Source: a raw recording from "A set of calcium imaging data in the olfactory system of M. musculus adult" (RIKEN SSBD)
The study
Two-photon GCaMP imaging in living adult mice of olfactory sensory neurons and of mitral/tufted cell dendrites in olfactory bulb glomeruli, under controlled nasal airflow. Series vary airflow rate, odor, dilution, and periodic versus continuous airflow.

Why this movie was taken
It is one trial of many, from a series with benzaldehyde and valeraldehyde. Here the odor is valeraldehyde 1:100 with continuous airflow instead of sniff pulses; the odor itself may be pulsed. Odor, dilution, airflow mode and cell type (mitral/tufted) are inferred, partly from file labels; the GCaMP variant is not recorded. Both panels show the same 509 x 24 µm strip (0.66 µm per displayed pixel, enlarged 3x). Top, gray: fluorescence, fixed contrast, lightly smoothed. Bottom: dF/F against the mean of 47-52 s, 4 µm blur: black no change, red +30%, yellow +80%, white +150% or more (clipped), blue -25%, cyan -50%. 207 frames, 0.106 s apart, each the mean of 3 scans, cover 47.0-68.8 s of a 76 s recording. Stimulus times are not recorded; onset near 54 s is only an estimate from other sampled trials. Motion and bleaching are uncorrected, so tissue shifts can mimic dF/F changes. The trial was not selected and may be uneventful.

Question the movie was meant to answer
Does fluorescence in the strip change around odor presentation under continuous airflow and, if so, where, when and in which direction?

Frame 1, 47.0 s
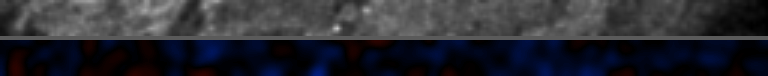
The strip crosses the glomerular layer of a living mouse's olfactory bulb, probably several glomeruli side by side: textured, GCaMP-filled neuropil is interrupted by dark gaps that may be blood vessels or unlabelled periglomerular cells and borders. If the labelling is as inferred, the signal comes from the apical dendritic tufts of mitral and tufted cells. Each glomerulus gathers axons of sensory neurons expressing one odorant receptor type. Those axons release glutamate onto the tufts, and depolarisation lets calcium in, which GCaMP reports as brighter fluorescence. Periglomerular and short-axon cells can inhibit the tufts or the sensory terminals, so a glomerulus may also dim. Sniffing normally delivers odor in pulses, and airflow itself can activate sensory neurons mechanically. Continuous flow removes that rhythm, so the trial asks how the tufts respond to valeraldehyde without sniff-timed input.

The tufts now appear to be at rest, before the estimated odor onset. Fluorescence differs from baseline only in weak, small patches, slightly more of them below than above, and no glomerulus-sized region stands out. This frame belongs to the baseline window, so such scatter is expected from noise, small tissue shifts or modest spontaneous activity. Resting fluorescence does not show which glomeruli will respond.

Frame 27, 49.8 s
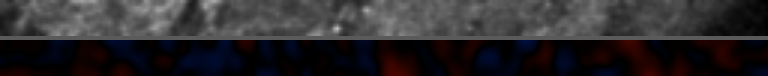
The tufts stay at rest: over these 2.8 s no stretch of neuropil brightens or dims and holds the change. The largest fluctuation is wider than a single process. Around 48.2 s nearly all the neuropil between the oblique dark gap and the small bright structures, about 100 µm, brightens by 5-10% on average, with patches higher, while the broad middle stretch beyond them does not. It is back near baseline by 48.4-48.5 s. A brief, shared rise in spontaneous input could lift the tufts of one glomerulus like this. A slight depth movement could too, since the sharp bright elements beside the gap gain most, so I would not call it a response.

Airflow alone is therefore not visibly recruiting any glomerulus anew. That does not make the tufts silent: steady mechanosensory drive or tonic firing would be absorbed into the baseline, because dF/F shows only departures from it. This flicker sets the level that an odor response must exceed, in both size and duration; covering a glomerulus-sized area is not enough.

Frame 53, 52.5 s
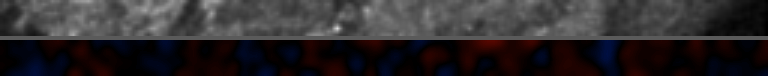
The tufts still show no sustained response; their fluctuations are weak and brief, but each can span a whole stretch of neuropil. The broad middle stretch, about 150 µm wide and so large enough for one or two glomeruli, is about 4% above baseline at 50.1-50.2 s, 6% below it at 50.7 s and back by 50.9 s. It then wanders by about 4-5% either way until 52.5 s, with no lasting trend. Neighbouring neuropil does not follow in step: the stretch beside the dark edge rises by about 8% at 51.0 s, when the middle is at baseline.

Tufts within a glomerulus share sensory input and inhibition, so small shifts in tonic firing could move their calcium together, and a fast GCaMP could follow within half a second. The tissue hardly moves sideways, and sideways movement would barely change the mean of such even neuropil, but slight breathing- or pulse-driven movement in depth remains possible. An odor response must therefore be stronger or last longer than this.

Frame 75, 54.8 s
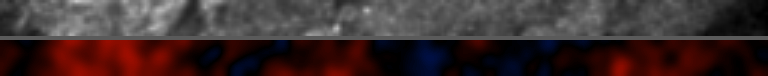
The tufts in one textured stretch of neuropil have probably begun an odor response. This stretch, bounded by the oblique dark gap at the end of the strip away from the dark edge, is at or just below baseline up to 54.7 s. By 54.8 s it has brightened by roughly 15% over about 80 µm, the scale of a glomerulus, while its texture stays largely in place. Its pre-odor fluctuations never exceeded about 2-3%, so this step stands out. Weaker rises of 7-8% appear at the small bright structures and near the dark edge, but the broad middle stretch does not join them.

If valeraldehyde has arrived, sensory axons would be releasing glutamate onto these tufts and driving calcium in. Such selectivity fits receptor-specific input, and the timing fits the estimated onset, but uneven movement in depth could also do this, so persistence must decide.

Earlier changes were weaker or brief. Much of the strip dimmed by only 2-4% at 52.9-53.2 s, with a partial recovery between; the stretch beside the dark edge gained about 9% at 53.8 s and lost it by 54.0 s; the middle stretch wandered by 4-5%.

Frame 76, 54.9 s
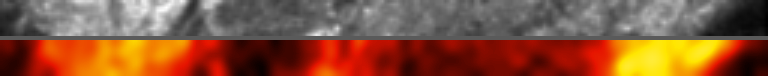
Tufts in two separate stretches of neuropil are now responding strongly, very probably to valeraldehyde. In about 0.1 s, the stretch beside the dark edge climbs from a weak rise to roughly 90% above baseline over some 80 µm. The textured stretch at the other end goes from about 20% to 50-60%. Both brighten throughout while the main gaps stay in place, and the rise far exceeds earlier flicker, so movement alone is an unlikely cause.

Each stretch probably contains a glomerulus whose receptor type binds the odor. Sensory axons releasing glutamate together, amplified by excitation shared among tufts, could produce so steep and uniform a calcium rise without sniff-timed input. The textured stretch was ahead at 54.8 s but has been overtaken, so my earlier focus on it missed the stronger responder.

The middle stretch gains only about 10-20%, which could be weak drive, out-of-focus signal or movement. No inhibition is visible.

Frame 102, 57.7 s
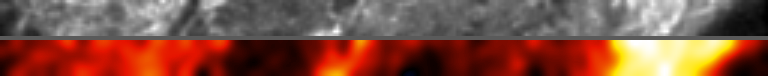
The tufts now respond in at least three stretches, each with its own time course but all paced by one rhythm. The middle stretch joins last yet strongly, climbing from about 15% at 54.9 s to roughly 95% at 55.2 s. Its next highs shrink to about 50%, 30% and 20-25%, with returns almost to baseline between the later ones. The textured stretch holds near 70-75% from 55.0 to 55.7 s, then declines to about 30% with only small ripples. Sensory adaptation or inhibition recruited by the odor could cause either decline; in a longer-exposure study, habituation of glomerular output arose mainly in the sensory neurons (PMC4585128).

Tufts beside the dark edge reach the clipped level at 55.1, 55.8, 56.3, 56.9 and 57.5 s and fall to about 45-55% in between; by 57.7 s they are already falling again. Highs every 0.6 s, without visible weakening, mean their drive is renewed about 1.7 times a second. The processes at the small bright structures pulse in step. A rhythm shared by several stretches points to a common input, either odor pulses or residual breathing, rather than bursting private to one glomerulus.

The neuropil between the oblique gap and the small bright structures gains about 20% at 55.2 s and is soon back near baseline, which argues against strip-wide movement.

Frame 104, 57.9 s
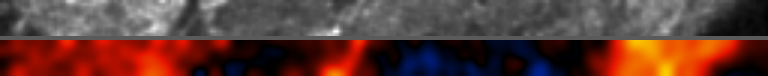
The tufts beside the dark edge lose calcium again, falling from around 120% above baseline at 57.7 s to 75% at 57.8 s and 50% by 57.9 s. This is their fifth fall since onset, and the low comes about 0.6 s after the previous one, so the drive is regularly intermittent, as odor pulses or residual breathing would make it. When drive pauses, extrusion and buffering clear calcium, and a fast GCaMP could follow; feedback inhibition might sharpen the fall.

The middle stretch drops at the same time, from about 15% to just below baseline, so it still follows the rhythm that carried its large early response, only more weakly. The neuropil short of the small bright structures falls too, by a few percent, so a small depth movement cannot be excluded for the last part of this dip, and inhibition remains unproven.

The textured stretch slips only from about 29% to 23%, with its gaps in place, so uniform dimming or lateral drift cannot explain the large fall. Its steadier calcium suggests more continuous drive or slower clearance. A narrow oblique band at the small bright structures weakens but stays elevated, probably a process pulsing with the odor response.

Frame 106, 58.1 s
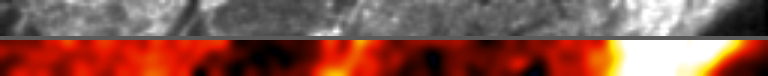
The tufts beside the dark edge are driven again on schedule: from about 50% above baseline at 57.9 s they pass 100% at 58.0 s and exceed 150% across most of the stretch at 58.1 s. So steep and uniform a rise suggests synchronous excitation, probably renewed sensory glutamate release amplified among the tufts, perhaps with release from inhibition. Clipping in dF/F hides the true peak.

This is their sixth high, about 0.6 s after the last, and the earlier ones were spaced the same way. Such regularity makes irregular bursting unlikely and favours an input that is itself rhythmic.

The middle stretch is near baseline at 58.0 s, then rises to about 15%, and more near the active tufts. It trails its neighbour by about half a frame at each high, so light spill alone, which would be simultaneous, does not explain it; weaker sensory drive does, with a slight depth shift still possible. The textured stretch gains only from 23% to 29%, with its gaps in place: its tufts feel the rhythm faintly on top of a steadier response.

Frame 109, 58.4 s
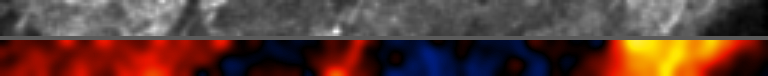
The tufts beside the dark edge lose calcium for a sixth time: they hold the clipped level at 58.2 s, then fall to about 105% at 58.3 s and 65% by 58.4 s. Drive has paused again, letting extrusion and buffering outpace entry.

The middle stretch reaches about 25% at 58.2 s, with two small spots brightening briefly, then slips just below baseline by 58.4 s. Rising and falling with its strong neighbour, as it did around its large onset response, it probably receives the same intermittent input at reduced gain. The neuropil short of the small bright structures also loses about 6%, so movement in depth could add to these small changes. The textured stretch declines only from about 27% to 20%, so such movement poorly explains the large fall.

The highs remain about 0.6 s apart, near 1.7 Hz. Other studies of anaesthetised mice report breathing from about 0.8 Hz (PMC3610170) to 2-4 Hz (PMC7378796), so residual breathing is a candidate; odor delivered in pulses would do the same. Neither breathing, odor concentration nor anaesthesia is recorded here.

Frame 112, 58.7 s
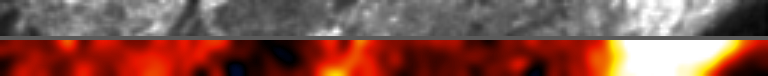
The tufts beside the dark edge go through another cycle of calcium loss and re-excitation. They sink to about 50% above baseline at 58.5 s, so the low I placed at 58.4 s was still deepening, then leap to about 120% at 58.6 s and exceed 150% across most of the stretch at 58.7 s. The rise, complete in about 0.2 s, is faster than the preceding 0.3 s fall, as expected if synchronous drive opens calcium entry abruptly and slower clearance follows. The high comes 0.6 s after the last, which keeps the 1.7 Hz rhythm going; odor pulses and residual breathing are the leading candidates, because bursting would not be expected to keep such even time.

The middle stretch is at baseline at 58.5 s and gains about 15% by 58.7 s, mostly after its neighbour's jump. Light spill would rise simultaneously, so it may explain the boundary but not this broader lag; weak, slightly delayed drive fits better, and depth movement remains possible. The oblique band strengthens over the same 0.2 s, while the textured stretch gains only about 4% on its 20%, almost outside the large rhythm.

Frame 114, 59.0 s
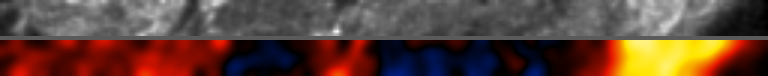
The tufts beside the dark edge enter another pause in drive. They are still near 135% above baseline at 58.9 s, with clipped spots, then drop to about 85% across the stretch at 59.0 s. The fall begins about 0.6 s after the last one, again on the 1.7 Hz rhythm. Extrusion and buffering probably outpace a reduced entry, though inhibition could contribute.

The middle stretch goes from about 14% to just below baseline within about 0.1 s. The oblique band loses more, the neuropil between the oblique gap and the small bright structures slips from about 4% to -1%, and the textured stretch from 20% to 16%. The size of the loss follows how strongly each stretch is pulsing, as a common pause in sensory drive would have it, with some shared out-of-focus fluorescence. A small depth shift could also cut across several stretches at once, and may account for the last few percent. The middle stretch's slight undershoot is therefore not secure evidence of inhibition, but its rhythm is most simply read as weak drive, since the same stretch responded strongly at onset.

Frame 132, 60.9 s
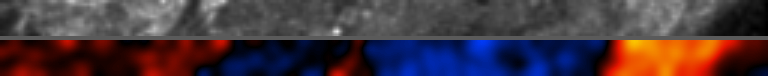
The tufts beside the dark edge keep cycling: calcium exceeds 150% above baseline at 59.3, 59.9 and 60.5 s, and falls between these highs to about 50%, where it stands again at 60.9 s. Highs have come every 0.60 s since onset, about 1.7 Hz, with almost no jitter. Raw fluorescence, less clipped than dF/F, reaches nearly the same height on every cycle, so these tufts show little adaptation. In other work, mitral and tufted cells follow odor pulses at 2 Hz and faster (PMC9145232), so pulsed odor could set this rhythm; very regular breathing could too.

At each high, an extra bright element appears beside the small bright structure and bright grains return in the middle stretch; these are probably processes activated with the rest. The tissue has crept sideways by only about 1 µm since onset and does not shift measurably in time with the cycle, so lateral movement does not make the swings; movement in depth is not measured.

The middle stretch alternates from about 15-20% above to 5% below baseline, dimming to about 10% below at 60.9 s as neighbouring neuropil and the oblique band also weaken; this is poor evidence for inhibition. The textured stretch declines to about 8%, probably through adaptation or waning drive.

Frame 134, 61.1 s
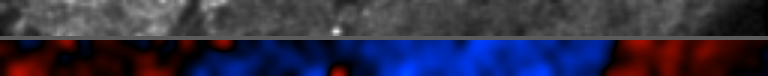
The tufts beside the dark edge have lost most of their odor-evoked calcium, because renewed drive has failed to arrive. From about 50% above baseline at 60.9 s, the level where earlier cycles turned upward, they fall on to roughly 25% at 61.0 s and 10% at 61.1 s, their lowest since onset. The earlier spacing predicted a high near 61.15 s. Roughly halving every 0.1 s looks like clearance with little new entry, if the sensor is fast. Odor may be ending, or a pulse or breath may be late or skipped; the next second should help separate these.

The middle stretch sinks to about 15-20% below baseline, deeper than its earlier dips. Inhibition or loss of tonic drive becomes more plausible, but the oblique band also fades and the neighbouring neuropil dims by about 7%, so depth movement remains a rival. The small bright structure stays bright and in place, arguing against a large shift. The textured stretch slips to about 3%, patchily, completing its decline.

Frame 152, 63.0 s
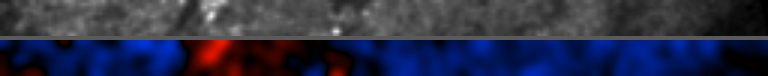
The odor-driven response in the tufts has ended. Those beside the dark edge slip slightly below baseline by 61.4 s and stay about 10% under it through 63.0 s. With no rebound for more than three former cycle lengths, a single late or skipped pulse or breath is now unlikely; odor has probably ended or fallen below what drives these cells. With it the whole rhythm has gone, from the other stretches and from the element beside the small bright structure, so those cycles depended on odor.

The textured stretch declines more slowly, crossing baseline near 61.4 s and reaching roughly 10% below it, 15% in places, while the middle stretch partly recovers to about 10% below. Lingering inhibition, reduced tonic drive or after-hyperpolarisation could cause such an undershoot. However, the bright elements beside the oblique gap gain up to 20-30%, and adjoining neuropil rises weakly; that argues against uniform bleaching. The tissue now sits about 1.4 µm to the side of its pre-odor position. Sideways shift of that size barely alters the mean of even neuropil, though it moves sharp elements, and an accompanying change in depth remains possible.

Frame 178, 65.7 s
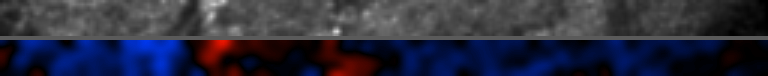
The tufts stay in their post-odor state: no glomerulus is re-excited, which strengthens the conclusion that valeraldehyde drive has ended even though continuous airflow presumably persists. The stretch beside the dark edge drifts from about 10% below baseline to roughly 5% below. The middle stretch returns almost to baseline at 63.3-63.4 s, dims again by about 10% at 63.6 s, then ends only slightly dim; that brief return is little more than the usual flicker.

The textured stretch does not recover, remaining about 12-14% down and deepest beside the oblique gap. After-hyperpolarisation, which I suggested earlier, fits poorly as a shared cause, because the strongest responder should then show the deepest undershoot. Lingering local inhibition or reduced tonic drive fits better: a repeat valeraldehyde trial of this strip shows the same slow undershoot with only about half the tissue displacement, while a benzaldehyde trial shows none in this stretch. A slow fall in fluorescence through local blood flow is another possibility. The bright elements across the gap stay up to 20-30% up, which probably does reflect the lasting small shift. The patch beyond the small bright structures gains 10-20% by 65.7 s, too local to be a glomerular response.

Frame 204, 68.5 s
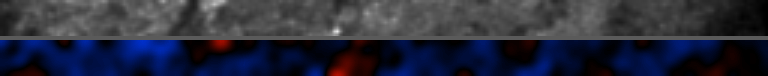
The tufts remain in their post-odor state. About 7 s after the large response collapsed, no glomerulus has been driven again, so continuous airflow, if still on, does not restart it. The middle stretch and the one beside the dark edge wander within roughly 10% of baseline. Weak patches appear in the middle stretch at 67.1-67.5 s but are gone by 68.1 s, and a thin oblique process near the dark edge shows only at 68.1 s. Both are within the pre-odor flicker and could reflect slight focus changes.

The textured stretch is still about 10% down, slightly less than before, easing to about 6% at 67.5 s. Such slow, partial recovery fits lingering inhibition or reduced tonic drive better than bleaching, which would not reverse. The gain across the oblique gap flickers, high at 66.9 s and reduced to a small spot at 68.3-68.5 s, while the lasting sideways shift does not relax.

An oblique patch at the small bright structures is up by roughly 15-30% in places. The odor-paced band there had already fallen to baseline when the response ended, and this gain built up only later. It is therefore probably a displaced bright structure or slow local change, and it does not count against the band having been odor-activated.

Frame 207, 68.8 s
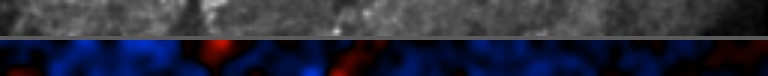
The tufts show no new response as the movie ends: the stretch beside the dark edge and the middle stretch stay within roughly 10% of baseline, and the textured stretch remains about 9% down. More than 7 s after the odor response collapsed, its lasting deficit is probably reduced tonic drive or lingering inhibition, though a depth shift or a blood-flow effect cannot be excluded from this trial.

The bright elements beside the oblique gap regain 20-30% within 0.1 s and hold it. Their sharp grains reappear together, which suits a small movement better than renewed calcium entry. The oblique patch at the small bright structures narrows but persists.

Overall, three stretches responded, beginning at 54.8-55.0 s and ending by about 61.4 s. The one beside the dark edge gave ten nearly equal pulses 0.6 s apart; the middle stretch rose almost as high as the textured one at first and then pulsed weakly in step; the textured stretch declined slowly with only small ripples. Inhibition remains unproven anywhere.

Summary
In an olfactory bulb glomerulus, sensory axons carrying one receptor type release the excitatory transmitter glutamate onto mitral and tufted cell dendrites (the inferred labelled cells). Calcium enters and GCaMP brightens; local interneurons can restrain this. From 47 to about 54.7 s the tufts showed only weak, brief fluctuations, mostly below 10%. At 54.8-55.0 s three stretches brightened steeply, probably as valeraldehyde arrived. Tufts beside the dark edge exceeded 150% ten times, at 0.60 s intervals, falling to roughly 45-55% between highs, so their drive was intermittent despite continuous airflow. The middle stretch peaked near 95% at 55.2 s, then faded within about 2 s to small pulses in the same rhythm. The textured stretch held near 70-75% until 55.7 s, then declined with only faint ripples; adaptation or recruited inhibition could explain both declines. Renewed drive failed around 61.1 s, and all responses were over by about 61.4 s. Nothing reactivated by 68.8 s, although the textured stretch stayed about 10% down.

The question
Yes: this trial clearly shows increases, and partly answers the rest. Little stands out at 47.0 s, whereas at 54.9 s the stretch beside the dark edge is roughly 80% up and the textured stretch about 50%; the middle stretch follows 0.2 s later. The first is still strongly elevated at 58.4 s but nearly lost at 61.1 s, and none is elevated at 68.8 s. Size, persistence and confinement to particular stretches make movement an unlikely cause; the tissue crept about 1.4 µm sideways but did not move measurably with the rhythm. A repeat valeraldehyde trial of the same strip gives the same three responses and ten pulses. Attribution to valeraldehyde is therefore very probable but not proven, because stimulus times are unrecorded and no blank trial was available. Decreases follow the odor: about 15-20% in the middle stretch at 61.1 s, and about 14% in the textured stretch at 63-66 s. They recur in the repeat, where the tissue moved less, so they are probably not just movement, but inhibition, lost tonic drive and blood-flow effects are not separated.

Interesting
1. One rhythm, unequally expressed. Tufts beside the dark edge swing by about 100 percentage points at 1.7 Hz, those of the middle stretch by about 25, those of the textured stretch by about 7. The pulses vary by under 3% in interval, and the repeat and a benzaldehyde trial each show ten at the same pace. This favours an external or breathing clock over bursting; mitral and tufted cells can follow 2 Hz odor pulses (PMC9145232). Under benzaldehyde the textured stretch does pulse, by over 20 points, so slow clearance there is unlikely, and steadier valeraldehyde drive is my guess. I am confident of the shared rhythm, not its source. Record respiration and odor concentration.

2. The three responders adapt differently. The stretch beside the dark edge keeps nearly equal highs, the textured one declines over about 5 s, and the middle one loses most of its response within 2 s. Receptor affinity, sensory adaptation or local inhibition could differ. Confidence in the difference is high, in its cause low. Use dilution series and simultaneous imaging of sensory axons.

3. Post-odor dimming depends on odor and place. After valeraldehyde the textured stretch sinks slowly; after benzaldehyde it does not, but the middle stretch sinks by about 24%. Inhibition outlasting excitation, or a pause in tonic firing, could do this. Confidence is moderate, from single trials. Add a calcium-insensitive reference fluorophore to track depth and blood flow, then block GABA receptors locally.

